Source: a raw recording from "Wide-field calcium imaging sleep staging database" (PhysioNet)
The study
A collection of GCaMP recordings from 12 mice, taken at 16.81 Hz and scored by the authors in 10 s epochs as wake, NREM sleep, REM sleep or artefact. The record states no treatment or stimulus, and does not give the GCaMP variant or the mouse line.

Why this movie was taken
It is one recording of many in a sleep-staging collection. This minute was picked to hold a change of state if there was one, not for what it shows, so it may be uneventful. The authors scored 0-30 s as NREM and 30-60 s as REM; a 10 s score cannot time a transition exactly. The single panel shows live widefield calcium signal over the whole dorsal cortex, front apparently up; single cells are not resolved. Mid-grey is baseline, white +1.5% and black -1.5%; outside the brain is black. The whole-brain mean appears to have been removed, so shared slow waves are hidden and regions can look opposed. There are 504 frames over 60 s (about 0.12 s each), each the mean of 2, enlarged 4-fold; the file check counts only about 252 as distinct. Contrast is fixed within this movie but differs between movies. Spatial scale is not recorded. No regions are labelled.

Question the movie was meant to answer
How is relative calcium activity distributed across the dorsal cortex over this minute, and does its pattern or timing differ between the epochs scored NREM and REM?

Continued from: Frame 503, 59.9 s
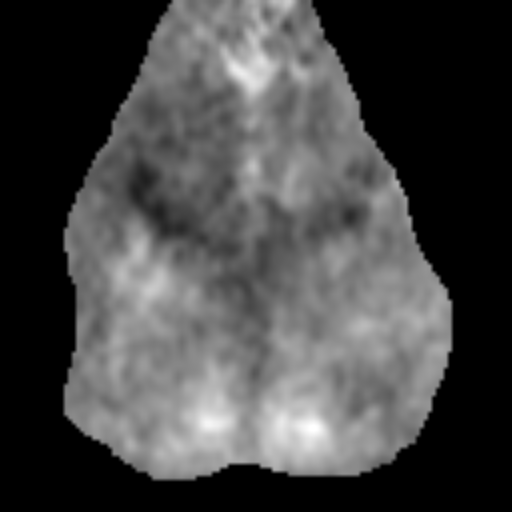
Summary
The dorsal cortex links motor, sensory, retrosplenial and visual areas through callosal and thalamic connections, and pooled GCaMP reports which areas are more active than the brain average. In the epoch scored NREM, motor and sensorimotor cortex fired repeated bilateral bursts (for example 0.2, 1.2, 4.2, 9.2, 10.5, 12.3, 20.0, 20.8, 23.5, 25.0 and 27.6 s) while medial posterior cortex usually ranked low. Posterior areas took brief turns in the lead, as at 3.8, 18.1, 22.2 and 23.7 s. These swings fit regional up- and down-states shaped by recurrent excitation, adaptation and thalamic drive, but no EEG is available here, and in similar mouse imaging such patterns did not track EEG slow waves (PMC9653484).

Beneath the swings the layout drifted. Frontal cortex averaged 0.7% above the mean until about 15 s but only 0.2% by 20-25 s, while medial posterior cortex rose from about -0.8% to -0.3%. A parietal and limb low dominated from about 32 to 43 s. The medial posterior lead became lasting from about 46 s, peaked near 52 s, and visual foci kept it to 59.9 s with sensorimotor cortex low. Rising cholinergic tone probably contributes, but was not measured. Mean removal hides shared waves, and blood volume, which rises from NREM into REM in mice (PMC7758068), could add slow changes.

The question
Yes, relative activity differs between the scored epochs, but it changes by degrees. NREM frames mostly show frontal and lateral sensorimotor areas leading with medial posterior cortex low (0.0, 8.3 and 24.1 s), whereas late REM shows visual cortex leading and sensorimotor cortex low (47-60 s). The drift starts about 15 s before the scored boundary, and early REM (30-45 s) is an intermediate layout in which parietal and limb areas are lowest. This agrees with mice in which an occipital-led, sensorimotor-low pattern grows over the 20 s before REM (PMC9653484). Another mouse in this collection shows a similar slow shift, and the same mouse shows the late-REM layout in other REM epochs.

Timing differs too: frontal-posterior swings are largest at 20-25 s, about halve in amplitude after 30 s, and large ones fall from nine in the last 10 s of NREM to two in the last 10 s of REM. Global synchrony cannot be determined, and two transitions cannot establish a general state difference.

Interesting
1. A lateral sensorimotor band and its posterior neighbour exchange rank. The band falls from about +1.0% to -0.8%, while the neighbour rises above the mean by about 13-15 s, still in NREM. The same two patches have the late pattern in REM and the early one in NREM in another recording of this mouse. The band also flickers with frontal bursts, but the neighbour's fine, fixed spots suggest vessels. Confidence in the reversal is high, in a neuronal cause low. Haemodynamic correction and local electrodes would test it.

2. Posterior cortex takes a lasting lead about 16 s after the scored REM boundary, although the drift began well before it. Cortical areas may enter REM gradually, or REM may contain substates. Confidence in the gradual course is moderate. Aligning EEG/EMG and acetylcholine-sensor recordings with unsubtracted calcium maps would separate these.

3. The frontal midline vessel pattern turns from dark to mostly bright by about 18 s, is brightest at 33-39 s, and turns dark again near 44 and 53 s within REM. Other recordings of this mouse show it bright in REM and dark in late wake or NREM. Blood-volume change could explain the slow part, but flips within about a second suggest movement or imperfect correction. Confidence in a vascular cause is low; simultaneous reflectance imaging and calcium-independent fluorescence would test it.

